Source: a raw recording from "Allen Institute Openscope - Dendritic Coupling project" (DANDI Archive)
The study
Awake head-fixed mice, free to run on a wheel, watched Gabor-patch sequences and natural movies while two depths of a visual cortical area were imaged at once. The collection was made to ask whether coupling between apical dendrites and cell bodies of pyramidal neurons depends on how well visual input matches predictions.

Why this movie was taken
It is one excerpt of many recordings, not chosen for what it shows. Female mouse 647715 (Rbp4-Cre;Camk2a-tTA;Ai93, 153 days old), anteromedial visual area; layer 5 pyramidal neurons express GCaMP6f (brighter when calcium rises with activity). Left panel: nominal depth 8 µm, aimed at apical dendrites. Right: 350 µm, aimed at cell bodies. Contrast is fixed over time but set separately for each panel; a bright cell can ghost at the same spot in the other panel. Two-photon, 9.5 Hz, motion-corrected and denoised by the authors, 3 raw frames averaged per frame (160 frames, 0 to 50.11 s), which blurs fast events. Scale not recorded. Natural movies, all in the habitual forward direction: 'flower' 0.7-9.8 s, 'Touch of Evil' 10.8-19.8 and 20.8-29.8 s, 'flower' 30.8-39.8 s, 'Touch of Evil' 40.8-49.8 s, with 1 s blanks between. Running speed 0 to 1 cm/s throughout.

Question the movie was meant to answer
When and where does calcium signal change in the dendrite-depth and soma-depth planes during familiar movies, and do changes in the two planes coincide?

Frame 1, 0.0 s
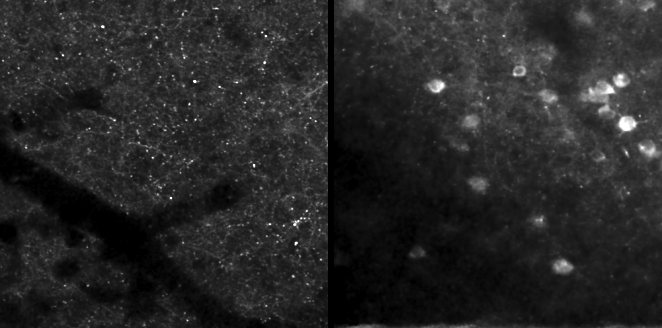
Layer 5 pyramidal neurons span most of the cortical depth. The cell body drives the spiking output, and an apical dendrite climbs to layer 1, where its tuft is known from other work to receive much of the feedback from higher areas. Sodium spikes can back-propagate up the trunk, and tuft inputs can trigger dendritic calcium spikes that promote bursting, so the two compartments may act together or separately. GCaMP6f reports calcium in both, and the experiment asks whether they change together while a resting mouse watches familiar movies.

At this moment the first clip has not begun, so this frame gives a starting level. In the superficial plane, fine processes and bright puncta fill the neuropil, probably tuft branches and spines cut at various angles, perhaps with some axonal boutons. Unlabelled blood vessels, one large and branching, leave dark gaps. In the deep plane, about fifteen to twenty somata stand out, clustered on one side. Several are rings, because GCaMP is largely kept out of the nucleus; one very bright cell looks filled, which could mean high calcium, strong expression or poor health. A single frame cannot separate activity from expression, and no dendrite can be assigned to a particular soma here.

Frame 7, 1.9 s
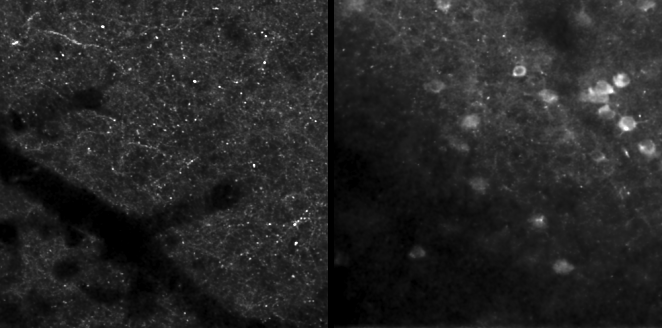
Several layer 5 neurons are recovering from spiking that began before the clip, while one superficial branch becomes active separately. An isolated soma and the lowest bright soma dim progressively, mostly within the first second. This fits GCaMP6f signal falling as pumps clear calcium after a burst. The very bright, filled cell also dims to a ring with a dark nucleus, so much of its earlier brightness was probably activity; poor health now looks less likely.

Other somata rise around clip onset: one at the side edge peaks near 0.9 s and fades, and one at the top edge is bright from 0.6 s. Frame averaging leaves unclear whether the flower clip drove them.

At 1.9 s, a long process and nearby segments light up in the superficial plane, having been inconspicuous at 1.6 s. The extended signal suggests a back-propagating or dendritic calcium spike, though an axon is possible. No visible soma brightens comparably then, but its parent may lie outside the deep plane, so this does not show decoupling.

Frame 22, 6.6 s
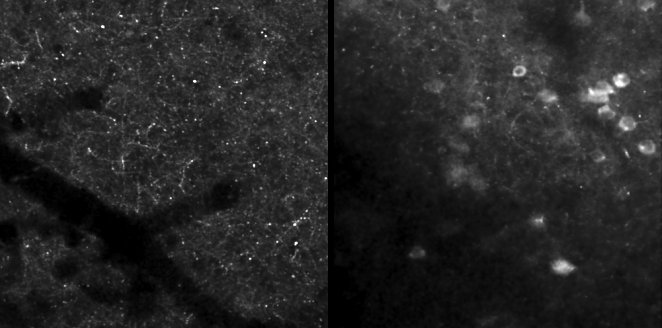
Layer 5 neurons become active in both depths twice in this interval. The process active at 1.9 s fades, and near the superficial plane's edge another branch starts at 2.5 s, peaks at 2.8 s and is quiet by 4.1 s. In the deep plane, a small soma beside the ring-shaped cell brightens at 2.8-3.2 s, and the upper neuron of the tight cluster jumps at 2.8 s and stays high to about 4.4 s. Its neighbours climb more slowly and peak near 3.8 s, as expected if repeated spikes build up calcium. The two planes therefore coincide here, although nothing ties the branch to either soma.

By 6.6 s, several scattered superficial processes are bright, including short segments at the edge and a branching set above the large vessel. They rise with a blurred, probably out-of-focus cell beside a dim one, both starting at 6.3 s; the lowest bright soma rises too. The blurred cell lies roughly beneath the branching set, so a shared neuron is possible. Fine branches and a diffuse blob do not look like ghosts of each other. Shared input to different neurons would also explain the coincidence, and a single coincidence cannot tie the activity to the flower movie.

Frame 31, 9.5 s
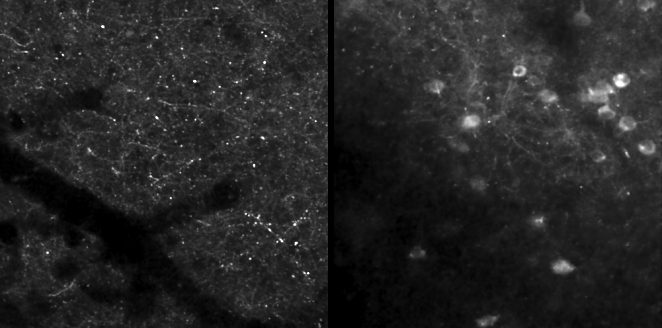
Layer 5 dendrites in the superficial plane fall quiet while deep somata keep firing, and then both depths become active again. The blurred deep cell fades between 6.6 and 7.6 s, consistent with calcium clearance after spiking. Within the branching superficial set, one stretch peaks only at 6.9 s, when other stretches and the blurred cell are already fading, so more than one neuron, or a branch acting locally, probably took part.

At 7.9 s the small soma beside the ring-shaped cell fires more strongly than at 3 s, together with a soma at the top edge, yet the superficial plane is near its quietest. The edge branch that accompanied this small soma at 2.8 s does not return, which argues against a shared neuron.

From about 8.2 s, one soma left of the tight cluster rises gradually, then jumps by 9.5 s as thin processes nearby become clearer, probably including dendrites. The lowest bright soma peaks again at 9.1 s, exactly when a beaded superficial process and a curved one at the edge light up; a soma at the bottom edge follows by 9.5 s. The beads could be spines or axonal boutons. All of this precedes the clip's end, so the blank did not cause it.

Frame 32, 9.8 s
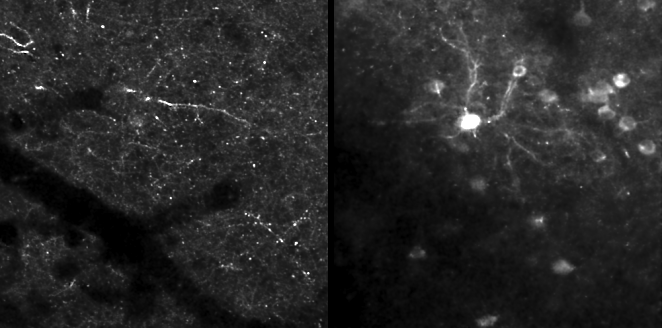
One layer 5 neuron left of the tight cluster now fires what is probably a strong burst, filling its soma and dendrites with calcium. The soma saturates within 0.3 s. Processes radiating around it sharpen into branches, several visibly joined to the soma, so many of the processes seen earlier are dendrites, most likely basal and oblique. Strands reaching a nearby ring-shaped soma also brighten while that ring barely changes, so they probably belong to the bursting cell.

In the superficial plane, a long process roughly above this neuron, a looped process at the edge and shorter segments flare together. All were faint at 9.5 s. Their shapes rule out a simple ghost of the soma, and a tuft invaded by back-propagating or dendritic calcium spikes would fit. This is the best candidate yet for coupling within one neuron, although the trunk is unseen and averaging hides which compartment led.

Most other somata hold steady and the lowest bright one dims, which weakens the earlier idea of broad shared drive.

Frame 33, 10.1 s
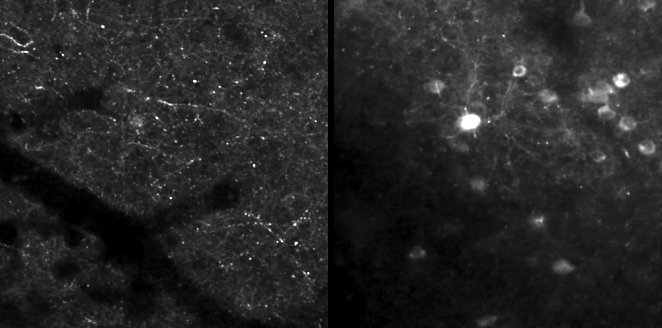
The bursting layer 5 neuron is now clearing calcium from its dendrites, while its soma stays loaded. Within 0.3 s its thin branches fade together along their lengths, but the soma remains filled and saturated, so any early decline there is hidden. Thin dendrites have more membrane per volume, so pumps can probably empty them faster than a cell body; continued somatic spiking is also possible. The strands reaching the ring-shaped soma fade with the other branches while that ring holds steady, which strengthens their assignment to the bursting cell.

In the superficial plane, the long process dims sharply over the same interval, and the looped one fades less. The shared rise and fall supports coupling between this soma and the long process, but does not prove it; the loop may belong to another neuron or hold a larger calcium load. A faint round patch directly over the soma is probably its ghost. The screen has just gone blank, but the burst began before that, so the fading need not reflect lost visual drive.

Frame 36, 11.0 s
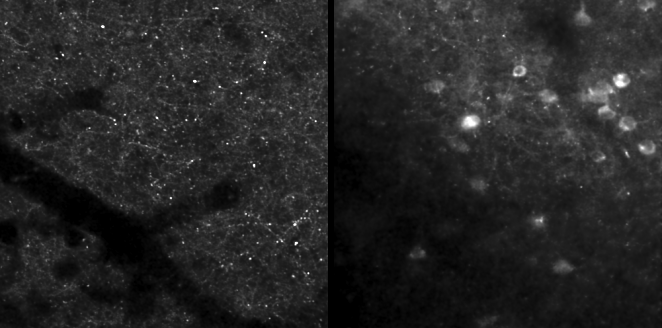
The bursting layer 5 neuron is now returning toward rest, with its tuft and thin dendrites clearing before its cell body. In the superficial plane the long process is almost gone by 10.4 s, while the soma is still saturated. The soma shrinks to a smaller saturated core by 10.7 s and shows uneven internal brightness at 11.0 s, so its calcium is falling. With no sign of a new flare in the branches, slower clearance from a large volume explains the lag better than continued firing. A soma outlasting its dendrites is therefore not evidence of decoupling.

The looped process also collapses by 10.4 s, which weakens the idea that it held a much larger calcium load; it could belong to this neuron or to one active at the same time.

The soma at the bottom edge fades too, while one at the top edge brightens from about 10.7 s. That rise straddles the start of "Touch of Evil", so averaging leaves open whether the clip drove it. Most of the tight cluster barely changes.

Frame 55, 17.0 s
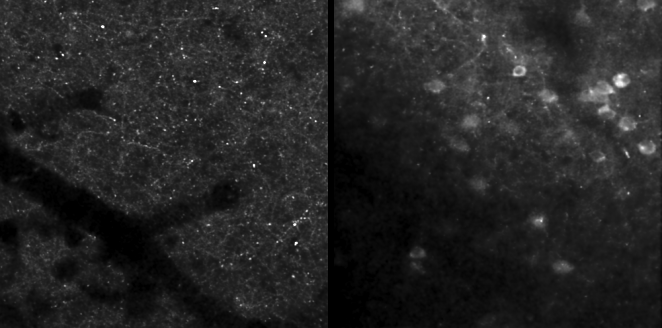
Layer 5 activity moves to other neurons, and a new set of dendrites fires in both planes while the earlier bursting cell settles. That soma loses most of its excess signal by 12.0-12.3 s and then fades slowly, without its branches flaring again, supporting prolonged clearance. A top-edge soma rises soon after the clip starts, is high from 11.3 to 12.3 s and falls back by about 14 s.

At 12.3-12.6 s, 1.5-1.8 s into "Touch of Evil", a long superficial process near the top, a piece of another at the side edge and several short stretches light up together. A hazy patch in the deep plane, above the bursting soma, rises and falls with them. The patch is probably an out-of-focus soma or branching trunk; it may be the parent of these branches, or a neighbour firing at the same moment.

A blurred cell follows at 12.9 s with a few short superficial stretches, and is gone by 13.9 s. By 16.1 s two deep somata, one at the corner, have risen together. Both dim by 17.0 s, when long, branching processes light up at the top of the deep plane, probably dendrites of a neuron with its soma outside view. The superficial plane shows no flare then, so its tuft is either weakly invaded or outside this thin plane.

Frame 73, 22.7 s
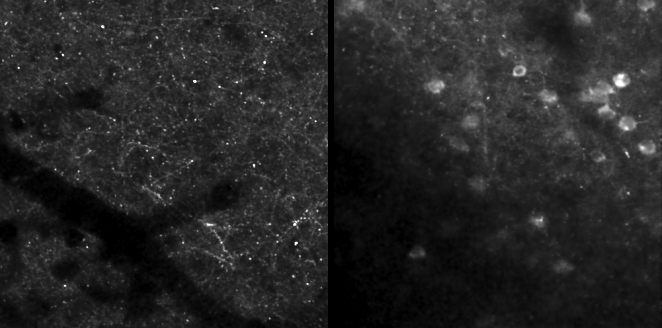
Layer 5 neurons stay mostly asynchronous, but one combination of dendrites and deep signal repeats before activity appears in both depths early in the next clip. The branching processes at the top of the deep plane fire again near 17.3 and 18.3 s, and a soma at the top-left corner flares at 18.0 s; neither has a superficial partner. One neuron in the tight cluster climbs from about 18.3 s to a peak at 19.5-19.9 s, then falls by 20.8 s, probably a spike train starting before the blank.

At 19.5 s the long superficial process near the top and its accompanying stretches light up again, and so does the hazy deep patch that rose with them at 12.3 s. The repeat makes a shared neuron, or a tightly coupled group, more likely than chance. It comes 8.7 s into the clip, where the first came at 1.5 s, so the image did not set its timing. The cluster neuron was already rising and is probably separate.

By 22.7 s, beaded, branching processes light up on both sides of the vessel's side branch, probably tuft dendrites, as separated deep somata brighten and a thin, straight process sharpens. The soma beneath one of the branches does not rise, so vertical alignment is a poor guide. Common drive or unseen parents would fit.

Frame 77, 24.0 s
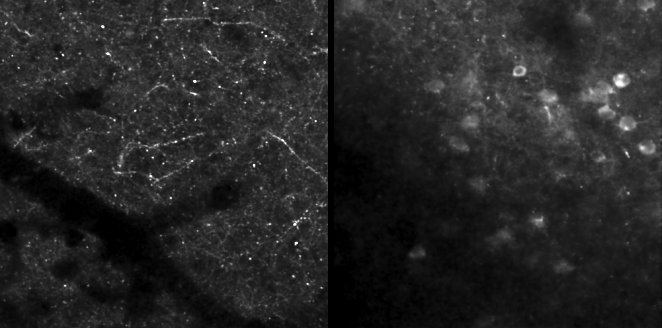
Dendrites in the superficial plane now show a second, much wider activation after the first has cleared. The deep soma active at 22.7 s falls sharply by 23.0 s, and the tuft branches beyond the vessel's side branch fade by 23.3 s, as expected when calcium is pumped out after brief activity. By 24.0 s, long processes across most of the tissue above the large vessel light up together, having been faint or invisible at 23.6 s.

This flare is not one unit. Part of it is the long process near the top and the stretches that fired at 12.3 and 19.5 s, and the hazy deep patch that accompanied them starts to rise again. The rest, including a hooked branch and a long process at the side, did not take part in those events, so at least two neurons or groups have probably joined. Back-propagating or dendritic calcium spikes would fit such extended filling better than isolated synaptic inputs.

In the deep plane, two short processes brighten in the same step and the blurred cell seen at 12.9 s is active again, with some of the same short superficial stretches. Most visible somata hold steady, so the parents probably lie outside this plane. The flare comes about 3.2 s into the clip, not at its onset.

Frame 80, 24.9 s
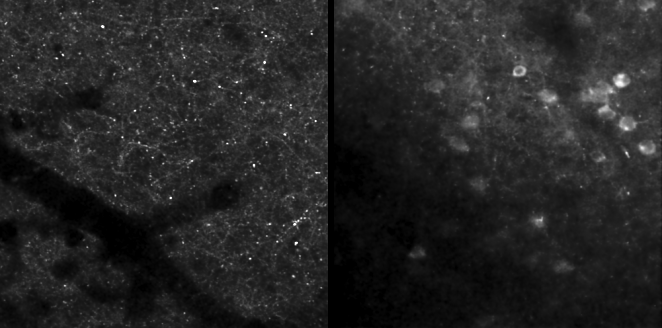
The dendrites that lit up at 24.0 s now clear their calcium, so the wide superficial flare was a brief event, not the start of sustained firing. Its two parts differ slightly in timing. The hooked branch and its companions peak at 24.0 s and are already falling at 24.3 s, as does the thin process below a steady soma in the deep plane. The long process near the top and its stretches are at least as bright at 24.3 s, when the hazy patch left of and below the ring-shaped soma also peaks after beginning to rise at 24.0 s. Each superficial part therefore has a deep signal on the same schedule, which fits two neurons, or two small groups, activated within about 0.3 s of each other.

By 24.6 s most of the signal has gone along the whole length of the branches, and by 24.9 s both deep signals are also near their earlier levels. The second short deep process was bright only near 24.0 s. The blurred cell fades over the same period. Most somata hold steady, so a general change in brightness is unlikely. The clip continues throughout, so its ending did not cause the decline.

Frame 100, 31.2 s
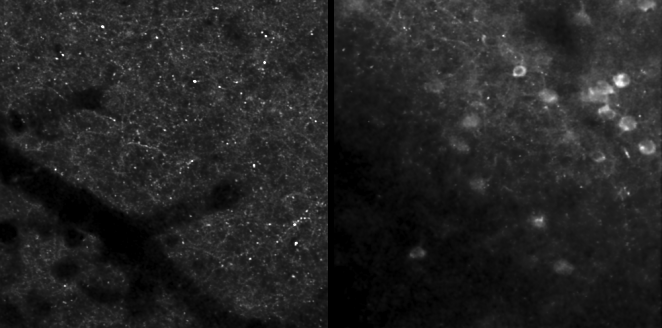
One layer 5 soma and a set of superficial processes load with calcium together and clear together. At 25.8 s the dim, slightly blurred soma to the side of the earlier bursting cell becomes bright and filled. Superficial branches above the large vessel, partly over this cell and reaching well to its side, light up with a short process beyond the vessel. The branches are near baseline by 26.5 s and the soma about 0.5 s later. Their shapes are not a ghost of the soma, so this is another candidate for coupling within a neuron, though synchronous neighbours remain possible.

The branching processes near the top of the deep plane fire again at 26.2 s and near 30 s, without a superficial partner. At 28.7 s the long superficial process seen at 1.9 s lights up again, once more without a visible soma. Its two events fall at unrelated points of different clips.

The upper neuron of the tight cluster climbs from about 28.7 s to a peak near 30.0 s and falls by 31.2 s. It made the same late climb in the previous "Touch of Evil" showing, peaking about 9 s into the clip both times. That makes it the best candidate so far for a response timed by the movie, although two showings are few.

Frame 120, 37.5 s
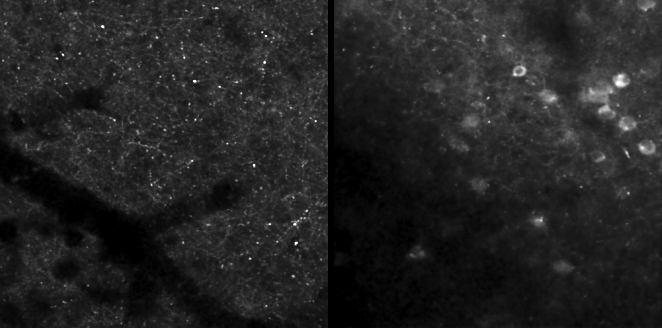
Layer 5 activity spans both depths again, and one pairing from the first flower clip returns. Near 31.8-32.1 s, soon after the clip starts, the corner soma and a few others brighten briefly while only scattered superficial puncta change.

At 34.0-34.4 s the blurred cell beside the dim soma reappears together with short superficial processes at the side edge. These are the same edge processes that lit up with this cell at 6.6 s, and they were dim in between. A shared neuron, or two cells that reliably fire together, therefore looks more likely than before. A long, thin process at the top of the deep plane fills at the same time, but it was silent at 6.6 s, so it probably belongs to another neuron whose soma lies outside view. A soma at the side edge also brightens. By 35.3 s these signals are almost gone. The compact spot among the branching deep processes flashes at 35.0 s, without a superficial partner.

The repeat also offers a test of visual locking. The blurred cell was active about 5.9 s into the first flower showing, but now appears 3.6 s in and is absent at 36.6 s, the matching point. Its activity therefore looks variable, not tied to one image, and most somata are steady through 37.5 s.

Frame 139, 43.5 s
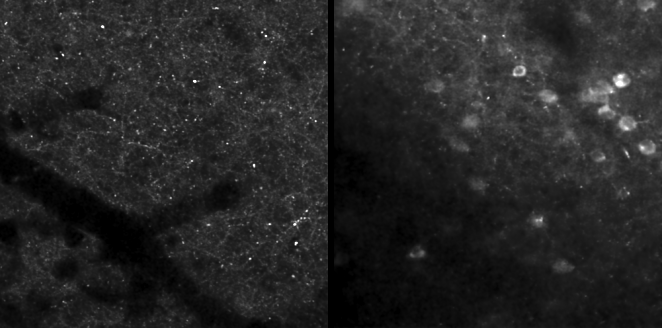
One layer 5 neuron fires through the end of the flower clip and then recovers, while dendrites elsewhere activate on their own schedule. A lone soma on the sparse side of the deep plane, silent until now, starts to rise at 38.8 s, is near its maximum by 39.7 s, stays high to about 41.0 s and is back to a dim ring by 42.5 s. Most of the rise precedes the blank at 39.8 s, so loss of the image did not start it; the plateau suggests continued spiking. No superficial partner rises with it. A long, curved process and a shorter one flare near the superficial plane's edge at 41.3-41.6 s, when the soma is already clearing calcium, so they probably belong to other neurons.

The compact spot and branching process at the top of the deep plane are active at 38.4 s and again, more extensively, at 42.5-42.9 s, then fade, probably one neuron firing repeatedly across clips. Its superficial dendrites, if any lie in view, again stay quiet.

At 42.5 s, near the matching point to 22.7 s, neither the deep soma that fired then, a different cell from the one above, nor the superficial branches beside the vessel's side branch recur. This weakens visual locking for those elements.

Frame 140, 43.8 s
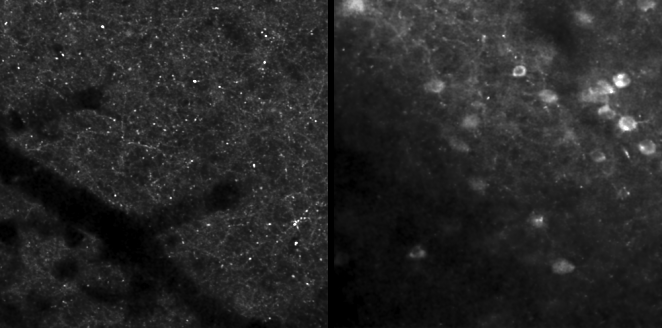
Several separated layer 5 neurons now raise their calcium together, within 0.3 s, while no superficial dendrite flares along its length. Somata at the top-left corner and along the top edge brighten, as do a dim one on the sparse side, the lowest bright one and one beside the tight cluster, whose cytoplasm brightens around a darker nucleus. The ring-shaped soma and several neighbours hold steady, so a focus shift or a change in overall brightness is unlikely. A shared input or brief brain-state fluctuation probably made a subset spike together, though chance overlap remains possible.

The superficial plane changes far less: scattered puncta begin to brighten, and no long branch lights up. Weak tuft invasion would fit, but so would tufts lying outside this thin plane, and dendritic signals could still be building. The movie is 3.0 s into its third showing, just before the point where the wide superficial flare appeared in the second, so the next moments will test whether that recurs.

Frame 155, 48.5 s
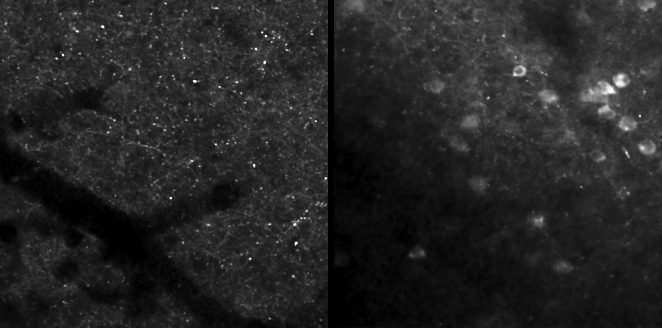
Layer 5 neurons let the shared rise at 43.8 s decay, while superficial activity follows it. Scattered superficial puncta and a short process beside the large vessel become brightest at 44.4 s, about 0.6 s after the somata. The blurred deep cell seen at 12.9 and 24.0 s peaks at the same moment, with some of the same short superficial stretches, so this pairing also repeats. The long branches of the wide flare at 24.0 s stay dark through the matching point, which argues against their being driven by one image. By 44.8 s the corner and lowest bright somata have dimmed, as expected for calcium clearance.

At 46.0 s scattered superficial branches, including a group near the top, light up while a large blurred deep patch, probably an out-of-focus soma, appears; both have largely faded by 47.0 s. They are far apart laterally, so synchronous neurons seem likelier than one cell. The corner soma fires again at 46.6 and 47.9 s without them.

The upper neuron of the tight cluster has been climbing since about 47.3 s. It made the same climb late in both earlier "Touch of Evil" showings and in neither flower showing, so this neuron is now a good candidate for a visually timed response. Most other cells show no such repeat.

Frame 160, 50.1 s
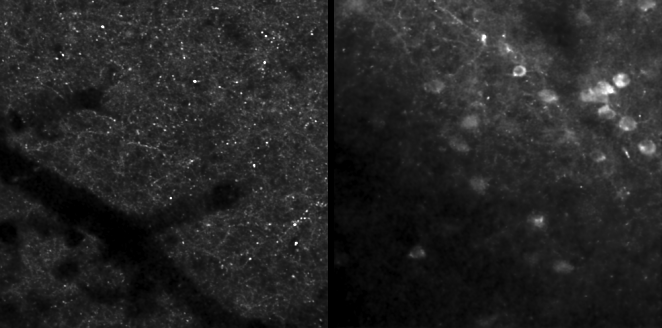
A layer 5 neuron, probably with its soma below the imaged plane, loads its dendrites with calcium over about a second as the clip ends. Near the top of the deep plane, the compact spot where thin branches converge starts to brighten at about 48.8-49.2 s and keeps rising to 50.1 s, while the long process running to it sharpens. The spot is probably an apical trunk cut across, giving off oblique branches, and the gradual build-up fits repeated spikes. The short processes just above the ring-shaped soma brighten with it, as they have in its earlier events, while that soma holds steady; they probably belong to the same hidden neuron.

This neuron has fired repeatedly since 17 s, and no superficial branch has consistently lit up with it. Its tuft may lie outside the thin superficial plane, or spikes may fade on the way up; in V1, calcium transients become rarer from soma to tuft (PMC6974354).

The upper tight-cluster neuron peaks again at 49.8 s, as it did about 9 s into both earlier showings of this clip, and a neighbour in the cluster flares beside it at 49.5-49.8 s. These rises began before the blank at 49.8 s, so image loss did not start them.

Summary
Layer 5 pyramidal neurons carry signals between deep cell bodies and superficial tufts through an apical dendrite. Spikes or dendritic calcium events raise GCaMP6f signal in these compartments, and it fades as calcium is cleared. Over 50 s in this resting mouse, activity was sparse and mostly brief. Several somata were bright at 0.0 s and dimmed within about 2 s; both depths then showed activity at 2.8 s and 6.6 s. The strongest somatic event came at 9.8 s, when one soma saturated, its dendrites filled, and a long superficial process flared; the thin branches faded within 0.3-0.6 s, the soma over the following seconds. One set of superficial branches fired with a hazy deep patch at 12.3-12.6 s, 19.5 s and 24.0-24.3 s, the last time as part of a much wider flare that cleared by 24.9 s. A soma and superficial branches brightened together at 25.8 s, and a blurred deep cell with the same edge processes at 6.6 and 34.4 s. At 43.8 s several somata rose together, followed by superficial puncta at 44.4 s. A probable hidden neuron loaded its trunk and branches repeatedly from 17 s to 50.1 s.

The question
The movie answers this in part. Calcium changed in brief, local events in both planes, with slower rises in some somata. The planes were active together more often than chance: the extent of activity in the two correlated at 0.62 (0.50 without the 9.8 s burst), against at most 0.27 when one was shifted in time. Coincidence was clearest at 9.8, 12.3, 19.5, 24.0, 25.8 and 34.4 s, and several pairings recurred, as expected for neurons seen at both depths or groups firing together. The planes diverged at 1.9 and 28.7 s (the same superficial process without a soma), at 7.9 s (somata without superficial activity) and in the hidden neuron's events. No soma was traced to its tuft, so coincidence does not prove coupling, and a missing partner does not prove decoupling. Most events did not recur at matching clip times. One tight-cluster neuron did, peaking about 9 s into all three "Touch of Evil" showings and late in neither flower showing. Averaging hides which compartment led.

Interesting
First, the same superficial branches fired with the same hazy deep patch three times, at unrelated points of the clips. It could be one neuron with its soma or trunk just out of focus, or a tightly coupled group. The repeat is clear; a single neuron is my guess. In V1, sibling tuft branches of one layer 5 neuron are highly correlated and their signals follow the soma closely (PMC6974354). Tracing the branches through a volume in sparsely labelled tissue would settle it.

Second, the bursting neuron's thin dendrites lost most of their signal within 0.3 s while its soma stayed bright (9.8-11.0 s). Somatic calcium events are also slower than dendritic ones in V1 layer 5 (PMC6974354), so clearance can explain this, but saturation hides the early somatic decline. I am fairly confident of the order, less of the cause. Unsaturated imaging with somatic recording would exclude continued spiking.

Third, one tight-cluster neuron climbed late in every "Touch of Evil" showing. V1 neurons can respond to this film in episodes precisely timed to it (PMC8397750), so a visual response is plausible. It is the best match among about thirty regions over only three showings, and it also fired early in the first flower clip. Many repeats with eye tracking would test it.

